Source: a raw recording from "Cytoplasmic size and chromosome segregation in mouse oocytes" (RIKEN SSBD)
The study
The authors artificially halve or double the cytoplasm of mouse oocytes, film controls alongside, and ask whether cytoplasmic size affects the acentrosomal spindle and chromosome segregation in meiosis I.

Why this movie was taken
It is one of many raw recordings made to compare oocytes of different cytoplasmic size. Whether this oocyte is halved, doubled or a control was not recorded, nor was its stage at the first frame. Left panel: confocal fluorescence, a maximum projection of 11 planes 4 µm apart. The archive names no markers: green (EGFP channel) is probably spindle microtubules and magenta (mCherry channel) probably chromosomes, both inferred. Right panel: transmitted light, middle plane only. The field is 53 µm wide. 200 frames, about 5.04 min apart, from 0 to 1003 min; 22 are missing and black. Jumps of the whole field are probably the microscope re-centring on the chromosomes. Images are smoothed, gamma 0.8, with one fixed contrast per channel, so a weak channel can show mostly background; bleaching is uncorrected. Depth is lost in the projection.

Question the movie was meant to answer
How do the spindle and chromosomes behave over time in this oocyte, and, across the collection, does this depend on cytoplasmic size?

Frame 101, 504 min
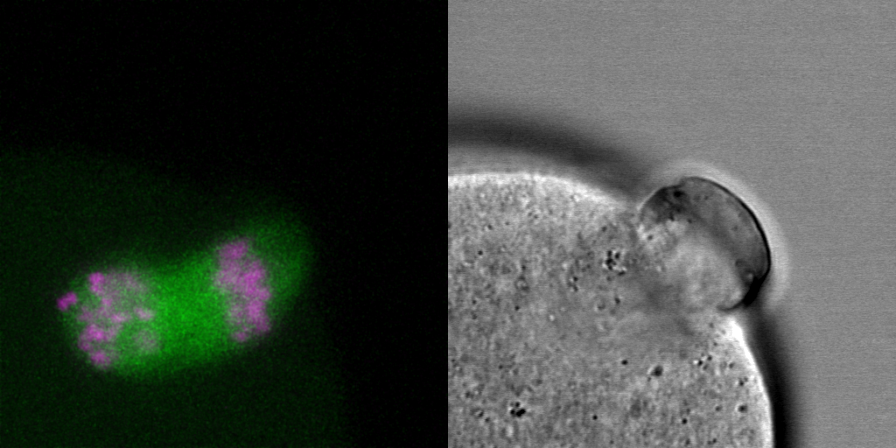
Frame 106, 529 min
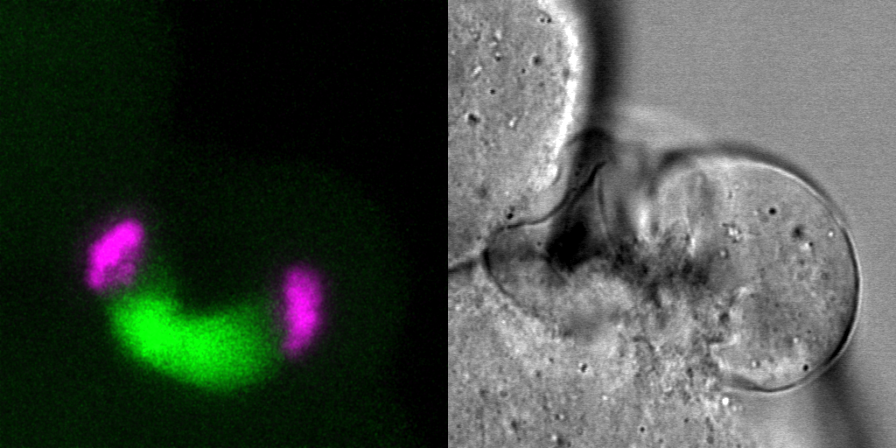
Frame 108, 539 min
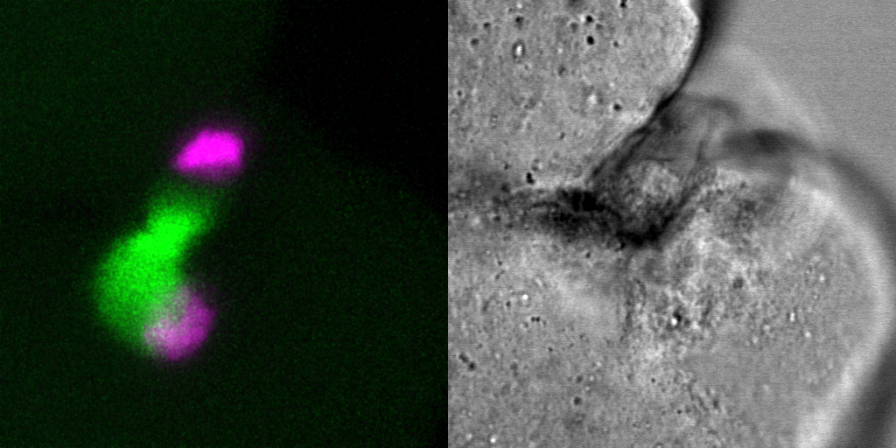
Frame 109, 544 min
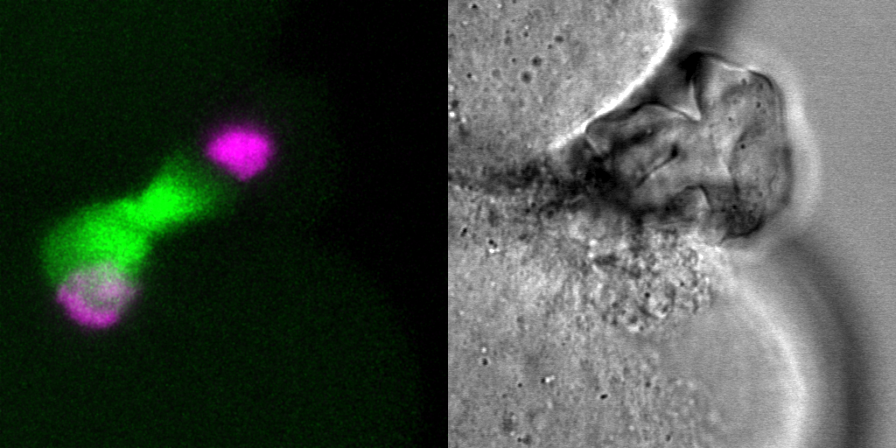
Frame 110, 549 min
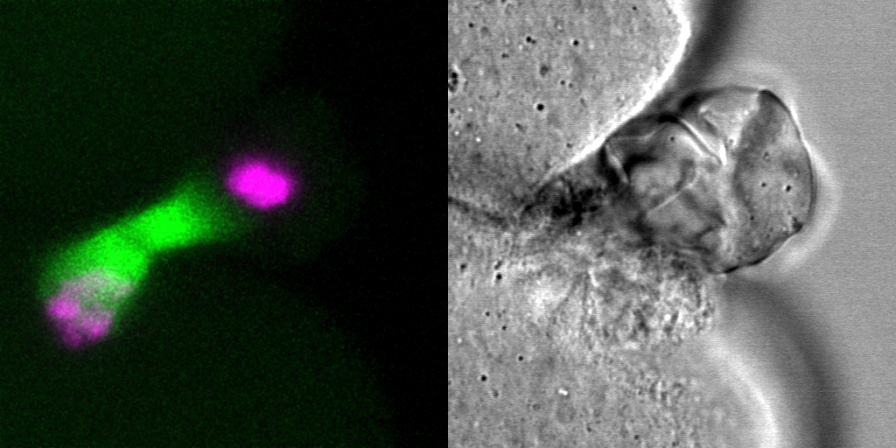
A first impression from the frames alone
Both chromosome sets seem to raise protrusions, but only one becomes the polar body. Seen: at 504-514 min one set lies in a surface bulge while the spindle bends into a U. By 529 min both sets are near the surface: one beside a folded dark protrusion, the other in a smooth, granule-containing bulge about 25 µm wide. By 544 min the retained set lies in cytoplasm continuous with the oocyte and only the folded protrusion remains as a polar body. Known: chromatin near the cortex remodels actin through Ran-GTP. Inference: a spindle lying along the cortex let both sets compete for extrusion, and asymmetry was settled only during telophase by one protrusion being reabsorbed. Control of the loser could depend on cytoplasmic volume.

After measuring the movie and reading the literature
Two rival bulges, only one polar body
In one mouse egg cell, both separated chromosome sets sat in their own surface bulge late in the first meiotic division, but after the spindle abruptly turned only one bulge became the polar body and the other merged back into the cell.

What could not be shown comes first. Frame 107 is missing at the decisive moment, and a pattern-matching test did not settle which chromosome set ended in the polar body: unmirrored rotation scored 0.706 and an out-of-plane flip 0.733. The claim kept is narrower: in 1 of 3 dividing oocytes, two bulges each held a chromosome set and only one became the polar body.

In this oocyte a bulge rises over the right-hand set as the homologues separate (frame 101), then a second lobe over the left set (102-103). At 105-106 both are plain, with the spindle arched between them. The right bulge's arc is 18-21 µm across at first and 32 µm by 106. Ten minutes later the line joining the sets has turned 84 degrees, a figure that holds whichever set is which. The smooth bulge is no longer separate, and the spindle constricts at the base of the folded one.

The reader's refuter fails. The neighbouring oocyte is a separate, brighter cell from the first frame; the bulge is dimmer and has a set within its outline. Projection could misplace a set in depth, and single fluorescence planes were not available; it cannot create the two rims, which are in one transmitted-light plane.

The later-bulging set probably won (about 60%): the arch keeps its handedness and the turn continues in one direction. Against this, the sets' total brightness merges after 108, peak-brightness order reverses in L40, and both assignments need nearly equal travel.

Of two other dividing oocytes, L40 turns 48 degrees in one frame and may switch sets, again undecided (0.908 v 0.924); its early bulge does not hold a set. L39 keeps its leading set and makes only a small chromosome-free bulge. L10 does not divide.

The sequence matches what is published for meiosis II: two protrusions, rotation, and collapse of the one over the retained set (PMC8448345), helped by a midzone furrow (PMC3179692). Rotation in meiosis I has been reported and disputed; PMC6168559 instead describes protrusion at the leading pole. What remains new is one meiosis I example with both sets in bulges. Searches covered openly licensed papers, and the source paper's text was unavailable.

Untested: actin, Ran and myosin as cause; cytoplasmic volume; normality, as no zona is visible and a neighbour presses close. Raw z planes for frames 98-110, including 107, would identify the winning set.

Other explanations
1. The smooth bulge is a neighbour or the ordinary surface: about 5%. Against: own rim, growth, dimmer green, the right set inside its outline; the neighbour is distinct from frame 1.
2. Out-of-plane flip, so the first bulge's set is the polar body and no switch happened: about 40% on identity. For: mirrored match scores 0.733 v 0.706. Against: it needs the spindle to turn over in 10 min, and arch handedness and direction of turning are kept.
3. Whole-oocyte rolling explains the turn: about 15%. For: the oocyte visibly shifts. Against: rolling does not remove a bulge.
4. The smooth bulge was not reabsorbed but the oocyte body flowed into it and widened it: about 30% for the detail; also ends as one polar body.
5. Mechanical disturbance (neighbour contact, no visible zona, micromanipulation) causes extra bulges: about 40% as contributor. For: L39 also makes an extra, chromosome-free bulge. Untestable here.
6. Projection places a set over a bulge it is not in: about 10%. The two outlines and two depths agree in 105-106, but single fluorescence planes were not available.

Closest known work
PMC8448345 (opened in passages), nearest: in mouse meiosis II two protrusions form over the two DNA clusters, the spindle rotates, and the protrusion over the internalised cluster collapses. Same sequence; differs in being meiosis II.
PMC6168559 (opened): says earlier meiosis I work disagrees, some reporting a parallel spindle that rotates 90 degrees after anaphase; its own meiosis I oocytes protrude at the leading pole. So rotation in meiosis I is already in print; left as new is one meiosis I example with two chromosome-holding bulges and loss of one.
PMC3179692 (opened in passages): meiosis II cap protrusion and midzone furrow help rotate the spindle.
PMC7341875 (opened in passages): narrow protrusions v wide bulges in meiosis I; no paired bulges in passages read.
PMC3690527 (opened in passages): one Cdc42 cap in anaphase I, two protrusions in anaphase II.

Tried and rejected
Neighbouring oocyte as the smooth bulge: rejected. A deep furrow making two lobes of one oocyte: rejected, since the upper-left cell is bounded separately in frame 1. Field jumps as cause of the turn: rejected, translation does not change an angle. Proving the switch of winning set by brightness, travel distance or pattern matching: failed; my first draft stated the switch too firmly at 80%. Projected distance to the outline is only supportive: it put sets lying in bulges 6-15 µm deep. Cytoplasmic volume: not testable.

